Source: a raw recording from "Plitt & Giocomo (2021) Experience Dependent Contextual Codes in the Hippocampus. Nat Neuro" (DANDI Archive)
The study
Head-fixed mice ran virtual-reality linear tracks whose appearance could be blended between two extremes (morph 0 and morph 1), while hippocampal CA1 was imaged by two-photon microscopy through an implanted cannula. The collection was made to study how prior experience shapes CA1 coding of position and context. 'Rare morph' mice trained largely on the extremes; 'frequent morph' mice saw all morphs equally often.
What is filmed: the CA1 pyramidal cell layer of awake female rare morph mouse R4 (CaMKII-cre hemizygous). Excitatory neurons express GCaMP6f (AAV1-CAG-FLEX), which brightens as calcium rises when a neuron fires. Left panel: fluorescence. Right panel, same field: rise above each pixel's median in this clip, divided by local noise; active cells are bright spots, fine speckle is noise. There is no aligned behaviour record, so running, position and reward are unknown. The clip lasts 44.95 s (140 frames, about 0.32 s apart), an excerpt of a longer recording. Each frame averages 5 raw frames (15.46 frames/s), with 2x2 binning, rigid alignment and smoothing over neighbouring frames, so brief events are blurred. Scale not recorded; orientation may be rotated or mirrored.
Question: which cells in this field change brightness, when, where, and separately or together?

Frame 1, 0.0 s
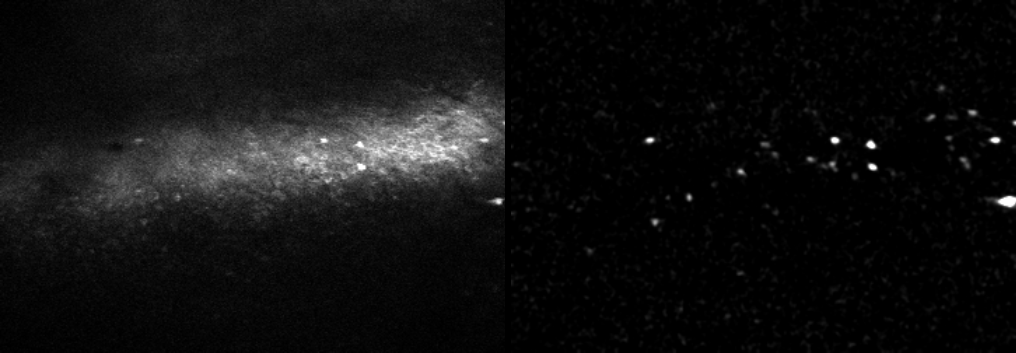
The CA1 pyramidal layer crosses this field as a hazy band of densely packed excitatory cell bodies, brightest toward one end, with darker layers on both sides that probably hold mostly dendrites and axons. CaMKII-cre restricts GCaMP6f to excitatory neurons, so a bright soma means calcium has entered during recent spiking, most informatively during bursts. GCaMP6f outlasts the spikes by hundreds of milliseconds, so a lit cell may already have stopped firing. In other work, CA1 codes place and context sparsely: each cell fires in a limited part of the track, while inhibition keeps most neighbours quiet. The study asks how prior experience shapes that code; without behaviour data, this clip can show only which cells fire and whether they do so together.

The network is already sparsely active. About five compact somata stand well above their own medians: one isolated in the dimmer stretch of the band, three near each other in the brighter part, and one near its far end. Weaker spots are scattered between them, while most of the layer is silent. The strongest signal lies outside the band at the field edge, tapering into a thin extension, perhaps a displaced pyramidal cell with its dendrite. These cells overlap in time, but their onsets precede the clip, so shared drive cannot be inferred.

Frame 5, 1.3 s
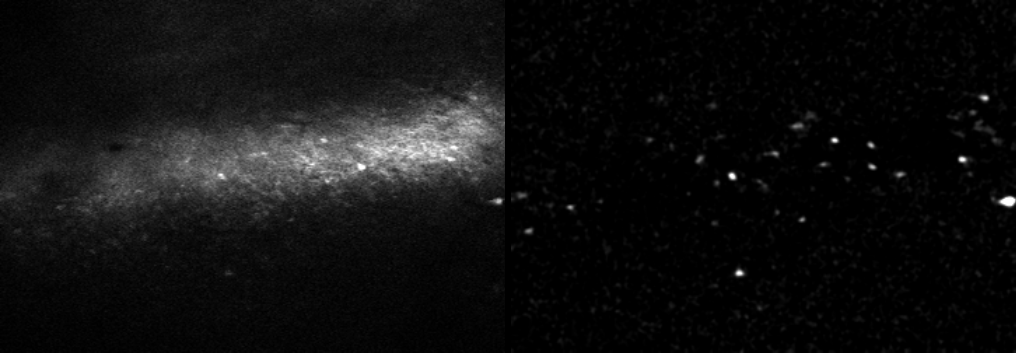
The active set is turning over: different pyramidal cells are taking up firing while the earlier ones fall quiet. The isolated cell in the dim stretch and the one near the far end lose most of their signal by about 1 s. The trio holds until about 1 s, then dims together, though one member stays bright in raw fluorescence, so its baseline is also high. This decay probably reflects calcium being pumped out after spiking stops.

New cells start at different times. One well outside the band, perhaps a displaced neuron, brightens by 0.6 s and peaks near 1 s; another near the far end also rises from about 0.6 s. A mid-band soma then lights sharply at 1.3 s, beside a fading weaker spot. These staggered onsets argue against one network-wide burst and would fit cells with different tuning, but without position data sequential place coding is a guess. The edge cell still looks fully lit above baseline, but its raw fluorescence is already falling smoothly, with about a third of its rise lost by 1.3 s, so a large calcium load clearing slowly fits better than continued firing.

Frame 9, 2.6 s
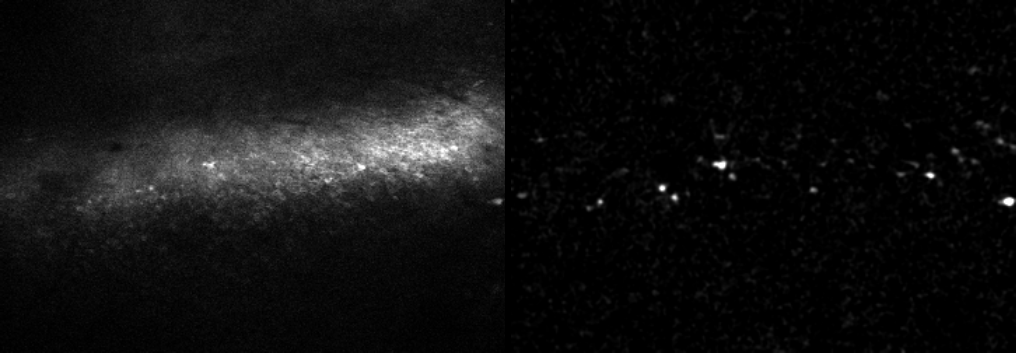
The active set hands over again, and this time several cells switch on almost together. The displaced neuron outside the band fades sharply by 1.6 s and is gone by 1.9 s. The mid-band soma stays lit through 1.9 s, then declines, while a cell in the dim stretch peaks around 1.9 to 2.3 s and is nearly dark by 2.6 s.

At 2.3 s a soma beside the declining mid-band cell, a close pair toward the dim stretch and a cell in the brighter part begin to rise; all are bright by 2.6 s. Shared excitatory input or a brief release from inhibition could recruit them, but smoothing hides their order within about 0.3 s. The inactive parts of the layer change no more than usual over this step, so focal movement is not the obvious cause.

The mid-band signal is irregular, perhaps two touching somata. Faint V-shaped processes nearby may be dendrites, though a connection is not visible. The edge cell keeps losing calcium, with well under half of its starting rise left.

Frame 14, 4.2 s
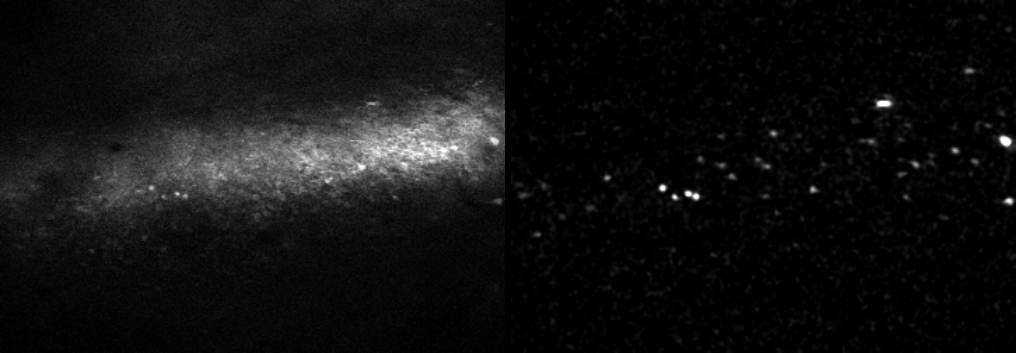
A cluster of neighbouring pyramidal cells now fires on staggered schedules, so the group that rose together near 2.3 s did not stay coupled. Its cell in the brighter part fades by 3.2 s and the mid-band signal is almost gone by 3.6 s. The close pair persists but splits: one soma dims around 3.2 to 3.6 s and rebrightens by 3.9 s, probably from renewed spiking, while its partner fades by 4.2 s. A third neighbour joins by 2.9 s and a fourth by 3.9 s. Focal movement alone would not explain such different time courses in adjacent somata. Another cell in the dim stretch flares only briefly, near 3.2 s.

At the bright end, a soma near the field edge rises from 3.6 s and is intense by 3.9 s, together with a flat, elongated signal at the band's margin, perhaps a dendrite or displaced cell, preceded by faint activity from 2.9 s. Their overlap may be chance. The edge cell outside the band is down to about a fifth of its starting rise, the tail of the smooth decline under way since the clip began rather than a fresh drop in firing.

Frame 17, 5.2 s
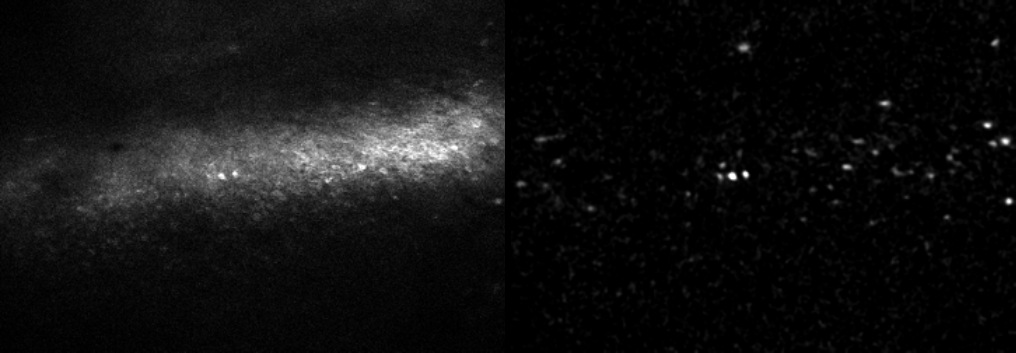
Firing passes from one local cluster to another along the band. The four neighbouring somata in the dimmer stretch fade together, from 4.5 s to near extinction by 5.2 s, though they had brightened at different times. The mid-band soma that first fired at 1.3 s, weakly lit again since 4.2 s, jumps in brightness at 4.9 s, so the same cell has been driven twice within four seconds. A second soma beside it is faint then and bright by 5.2 s, so it lags by roughly one frame, while two weaker spots flank them. Reduced excitation or local inhibition could have ended the first cluster's firing. However, its shared decline coincides with changes in many weak spots, so a small focal shift may exaggerate the handover.

At 5.2 s about eight sources scattered along and outside the band brighten in the same step, mostly weakly. One is diffuse and well outside the band, perhaps a displaced neuron slightly out of focus; another is a soma in the brighter part. A brief shared drive could reach them, but so could a focal shift. The soma near the edge and the elongated marginal signal decay more gradually. Place or context coding cannot be inferred.

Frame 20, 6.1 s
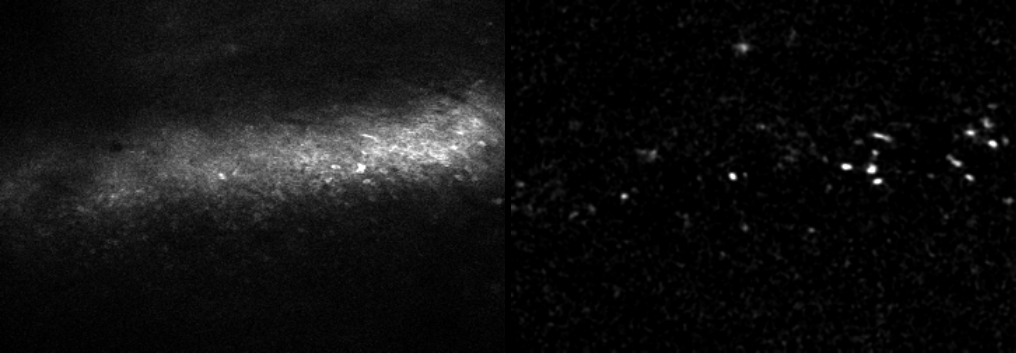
Firing shifts again, now into the brighter part of the band, where neighbouring pyramidal cells join in sequence. One soma, already weakly lit at 5.2 s, is intense by 5.5 s. Two close neighbours brighten around 5.8 s and are strong by 6.1 s; the larger is one of the trio that opened the clip, so it is firing for a second time without its earlier partners. The group overlaps without sharing a single onset. Local shared input could recruit them, though separate inputs remain possible.

Nearby, a thin, elongated signal strengthens from 5.5 s and is also visible in raw fluorescence. It is probably calcium in a dendrite, but no connection to a lit soma can be traced. Toward the bright end, a curved signal and a soma beside it also strengthen, and another soma appears only at 6.1 s. With these, more sources are lit around 5.8 s than at any earlier moment. Slight focal movement could contribute to these changes.

Meanwhile, one mid-band soma stays lit as its partner nearly fades, so their firing was not tightly coupled. The edge soma within the band dims by 5.5 s, while the edge cell outside it is nearly back to baseline after its long decay.

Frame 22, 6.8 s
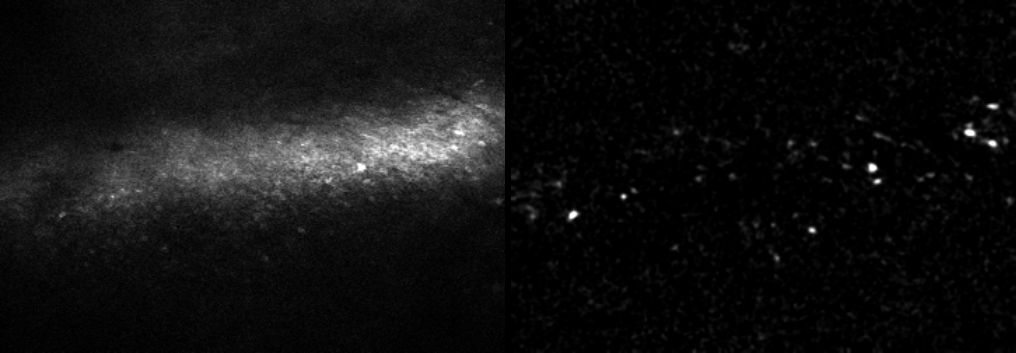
The local cluster in the brighter part breaks up while pyramidal cells far apart take over. Of its three somata, the one that lit first on the dim side fades from 6.5 s and is nearly dark by 6.8 s. The largest stays intense, and its close neighbour dims only later. Brief overlap therefore did not make these cells a lasting unit. The dendrite-like signal also fades while the largest soma stays lit, so that soma is a less likely parent.

At nearly the same time, three well-separated cells rise: a soma near the dim end, clear by 6.5 s, a small source outside the band on its lower-density side, and a flat soma at the bright end. A neighbour there intensifies, while the curved signal and its adjacent soma fade. Common input could reach such distant cells, but chance overlap is equally plausible.

The mid-band soma and the diffuse displaced source outside the band fall over about two frames, as expected when calcium clears after spiking, though slight focal movement may contribute.

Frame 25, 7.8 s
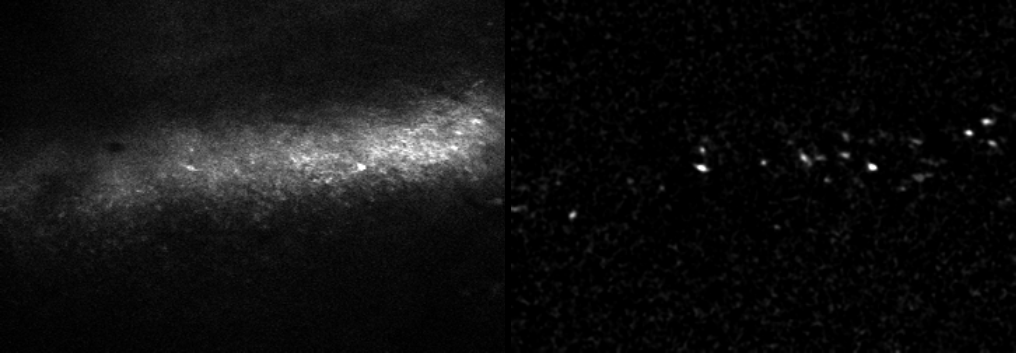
One pyramidal cell's calcium outlasts its local group, while new cells join separately. The largest soma in the brighter part is still strong at 7.8 s, but its close neighbour collapses by 7.1 s and is nearly dark by 7.4 s. The large cell has in fact been declining gradually since its peak at 6.1 to 6.5 s, losing about half of its raw rise by 7.4 s, so a big calcium load clearing slowly would suffice, although further spikes may prolong it.

The three distant cells that rose together also separate. The source outside the band is gone by 7.4 s, the flat bright-end soma fades over the same period, and the dim-end soma holds until 7.1 s before declining. Their different durations weaken the case for a shared drive, without excluding a common trigger.

Mid-band, an elongated soma, possibly with its proximal dendrite, rises from 7.1 s and is intense by 7.4 s; a smaller neighbour joins only at 7.8 s. Another bright-end cell emerges at 7.4 s and strengthens as two neighbours dim. Several weaker, irregular signals also rise around the large soma, perhaps partly out-of-focus cells or dendrites.

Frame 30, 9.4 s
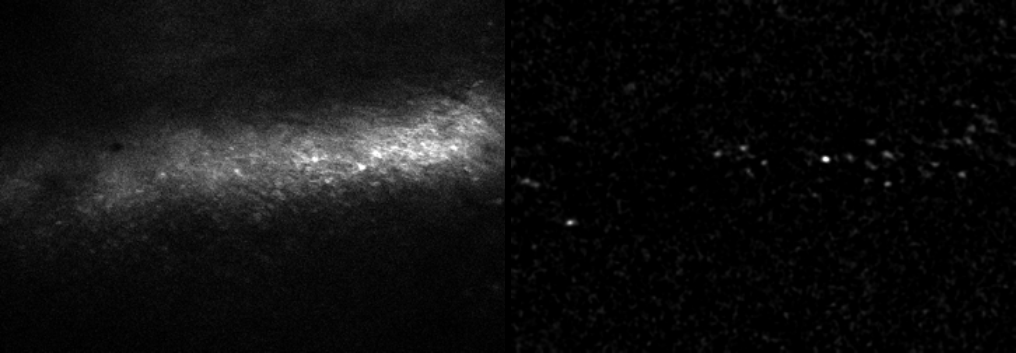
Population activity first spreads mid-band, then thins until one pyramidal cell dominates there. The elongated soma dims sharply by 8.1 s while its smaller neighbour holds a frame longer, so these two neighbours overlapped only briefly. The large soma's slow decline pauses around 8.1 to 8.7 s, perhaps from a few more spikes, then reaches near baseline by 9.4 s. It still looks bright in raw fluorescence, so a high baseline, not continuing activity, now makes it conspicuous.

Between them, a compact soma lights by 8.1 s and holds to 8.7 s, while a chain of elongated signals strengthens. These may be dendrites or partly focused somata, and slight focal movement could add to their joint rise. A cell within the chain emerges at 8.4 s, is intense by 8.7 s and persists as the rest fades, favouring its own sustained or repeated spiking.

A source outside the band comes and goes by 9.1 s, and a bright-end cell outlasts its neighbours before fading. Near the dim end, a soma peaks around 9.1 s, probably a neighbour of the earlier one because its position differs slightly.

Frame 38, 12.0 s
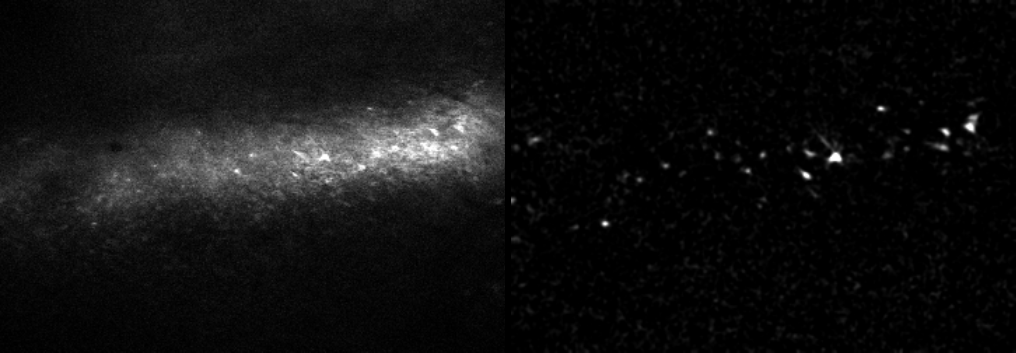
Firing starts weakly, then strengthens abruptly in a mid-band pyramidal cell as the cell that dominated at 9.4 s gives way. The newcomer lies directly beside it, faint at 10.3 s and equally bright by 11.0 s. By 11.6 s its triangular soma is intense, with fine processes fanning to one side, probably its dendrites. In other work, back-propagating spikes carry calcium into dendrites, so a strong burst could light both.

Several cells brighten over the same step: an elongated soma nearby and at least two at the bright end, all still strong at 12.0 s. Shared input could recruit them. Two cells lit earlier, one on the band's brighter side and one toward its dim stretch, dim meanwhile, but both had already begun to fall after peaking at 10.7 to 11.0 s, as expected from calcium clearance. The inactive layer changes no more than at other times, so a focal shift, though possible, is not needed to explain the handover.

At the dim end, firing is separate: one soma fades by 9.7 s as a neighbour briefly peaks, and another lights only at 12.0 s.

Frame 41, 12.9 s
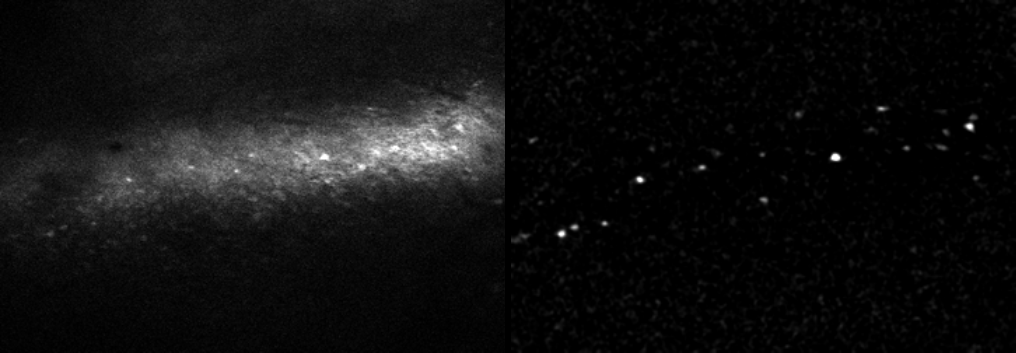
The balance of firing moves toward the dim end, while the mid-band and bright-end cells recruited around 11.6 s decay at their own rates. The triangular soma stays intense, but its fine processes are faint by 12.3 s and gone by 12.6 s. If they are its dendrites, this fits faster calcium clearance from thin branches with more membrane per volume, although a small focal change could also remove them. Its elongated neighbour fades over three frames and is almost gone by 12.9 s. At the bright end, one soma remains strong while its companions dim gradually, so the earlier joint onset did not produce equally lasting activity.

Toward the dim end, pyramidal cells join in a stagger: the soma lit at 12.0 s peaks near 12.3 s and weakens by 12.9 s, two others build from 12.3 to 12.6 s, and a fourth becomes bright only at 12.9 s. Such overlapping turns could be sequential coding, but without position that remains a guess.

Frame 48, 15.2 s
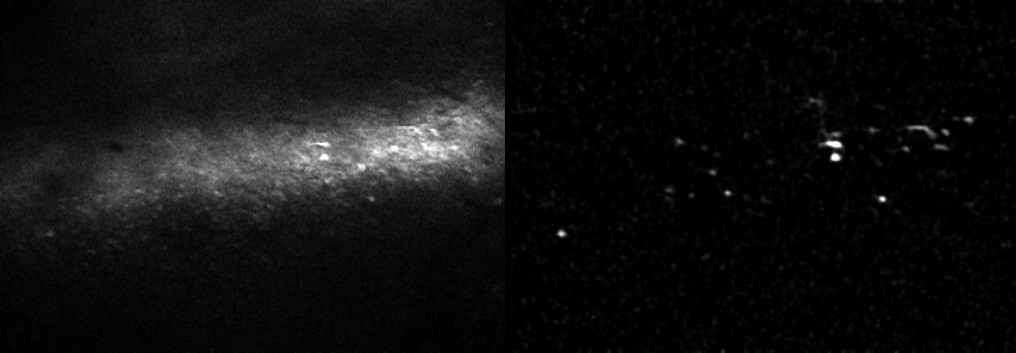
One mid-band pyramidal cell renews its firing and its immediate neighbour then joins. The triangular soma dips until 13.3 s, then brightens again to a peak near 14.2 s, and a fine process reappears beside it at 13.9 s. This strengthens the dendrite reading and suggests renewed spiking rather than slow calcium clearance alone. A flat soma next to it lights at 14.6 s and is intense by 14.9 s as the triangular cell begins to weaken. The processes now converge near the flat soma, so some may be its dendrites. The lag argues against one simultaneous burst but leaves room for shared input. The inactive layer shifts and blurs slightly between about 13 and 15 s, so weak changes here deserve caution.

Elsewhere, firing is less coupled. The dim-end group collapses around one soma that peaks at 13.3 to 13.6 s, loses more than half of its rise by 14.2 s and then levels off. A mid-band pair appears at 13.6 s, but only one member stays bright through 14.6 s. Toward the bright end, a curved, probably dendritic signal emerges at 14.9 s as the earlier dominant soma there has faded, and a lone cell at the band's margin lights abruptly at 15.2 s.

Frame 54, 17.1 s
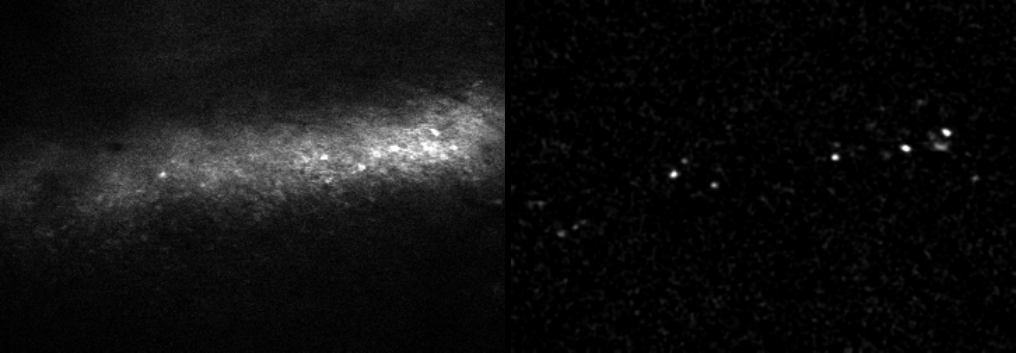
Pyramidal cells far apart finish their events while others keep firing, so activity again turns over cell by cell. The lone cell at the band's margin peaks at 15.5 to 15.8 s and is gone by 17.1 s, like a short burst followed by calcium clearance. The dim-end soma, which had been fading, fires again: it climbs from 15.5 s to a second, smaller peak near 16.2 s and then falls back over about a second, a course that needs only a burst and clearance.

Mid-band, the fine processes vanish by about 16.2 s while the flat soma is still bright, again fitting faster clearance from dendrites. That soma then fades, and its compact neighbour, probably the triangular cell, outlasts it.

At the bright end, the curved dendrite-like signal disappears by 16.5 s as a soma beside it strengthens. Their opposite courses make that soma an unlikely parent. It and a second soma toward mid-band build together from about 15.8 s and stay lit, which could reflect shared input or coincidence. A dim-stretch soma joins separately, faint at 16.8 s and bright at 17.1 s.

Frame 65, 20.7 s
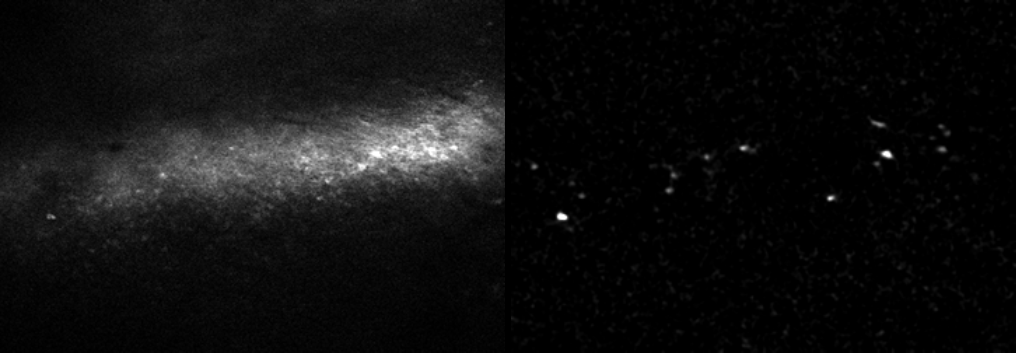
A local group of pyramidal cells in the dim stretch fires in overlapping turns, then gives way to new activity far apart along the band. The soma that lit at 17.1 s stays intense through 18.8 s, and a neighbour joins weakly by 17.8 s. A cell touching it, faint at 18.8 s, is the brighter of the two by 19.4 s, and another beside them peaks near 20.0 s. All are dim by 20.7 s. This relay could reflect staggered inputs or successive place fields, but without position data that is a guess.

Toward mid-band, a separate soma holds from 18.4 to 20.0 s and then fades. The two bright-end cells that built together uncouple: one is lost by 18.4 s while the other declines slowly to about 19.4 s, weakening the case for sustained common drive.

By 20.7 s a dim-end soma lights abruptly, as a brighter-part cell that was faint at 20.0 s and another nearby also become strong. Shared input is possible, as is coincidence.

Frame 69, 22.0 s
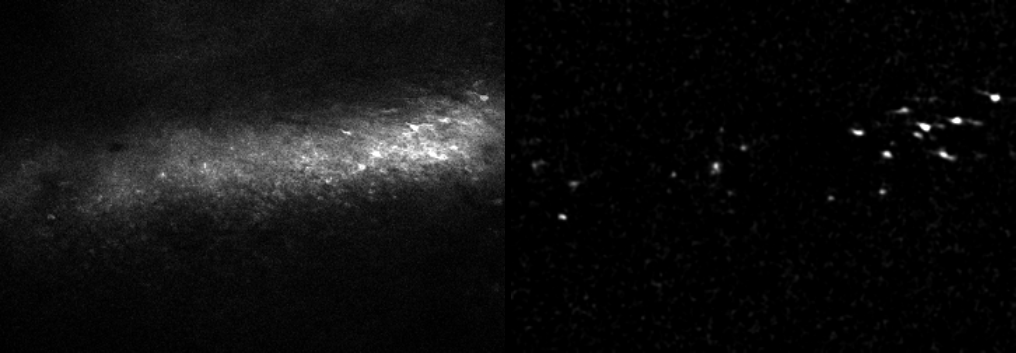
The bright end now undergoes a dense local recruitment, with about seven pyramidal cells joining over roughly a second, much as the brighter part did near 6 s but with stronger individual signals. One on the mid-band side is faint at 21.0 s and bright by 21.3 s. Two close neighbours and a cell beyond them strengthen from 21.3 to 21.7 s, and an edge soma, first clear at 21.7 s, is intense by 22.0 s, as a curved signal also peaks. Several are obvious in raw fluorescence. The order runs loosely toward the bright end, but so few cells cannot establish a travelling wave. Shared excitation or local disinhibition is plausible; the spread of onsets fits poorly with one brief burst such as a single sharp-wave ripple. The inactive layer changes little over this second, and the large soma lit at 20.7 s stays in place and only dims, so a focal shift is unlikely to be the main cause.

Thin tapers on the edge soma and others are probably proximal dendrites filling with calcium. Meanwhile the dim-end soma and the compact brighter-part cell hold to 21.3 s, then decline together, so activity is redistributed rather than raised everywhere.

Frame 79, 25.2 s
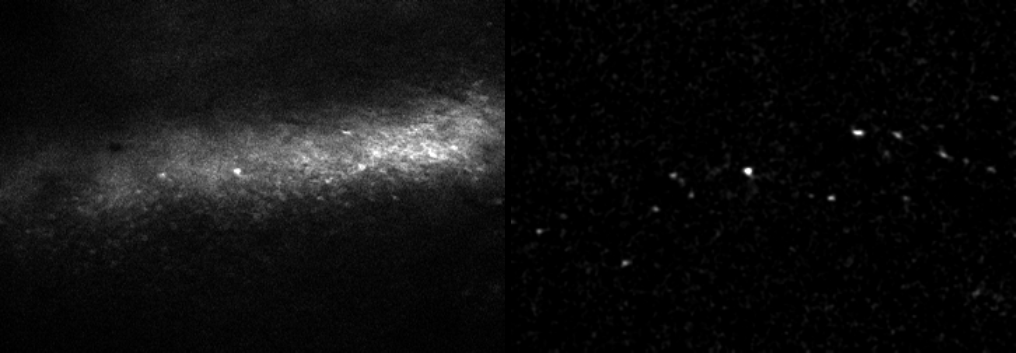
The bright-end group disbands gradually, each pyramidal cell decaying on its own schedule, so its crowded recruitment did not become sustained joint firing. One soma near the edge soma fades by 23.0 s and the central soma by 24.3 s, while the edge soma stays strong to 23.6 s before declining. Its thin taper is almost gone by then, again consistent with faster calcium clearance from a dendrite. The soma at the end of the curved signal declines slowly, with a touching lobe appearing briefly around 23.6 s, perhaps a neighbour or part of its dendrite.

The group's mid-band-side member fades toward baseline by 24.3 s, then brightens sharply at the same place by 25.2 s. That reversal implies renewed spiking while the rest stay dim. The compact brighter-part cell also fires again, near 24.6 s.

In the dim stretch, the soma that led the relay at 17 to 19 s returns: bright by 22.6 s, it holds to 24.3 s and then weakens. Another, closer to mid-band, lights abruptly at 25.2 s, about one frame behind the reactivated bright-end cell. Shared input could drive both, but one coincidence cannot establish it.

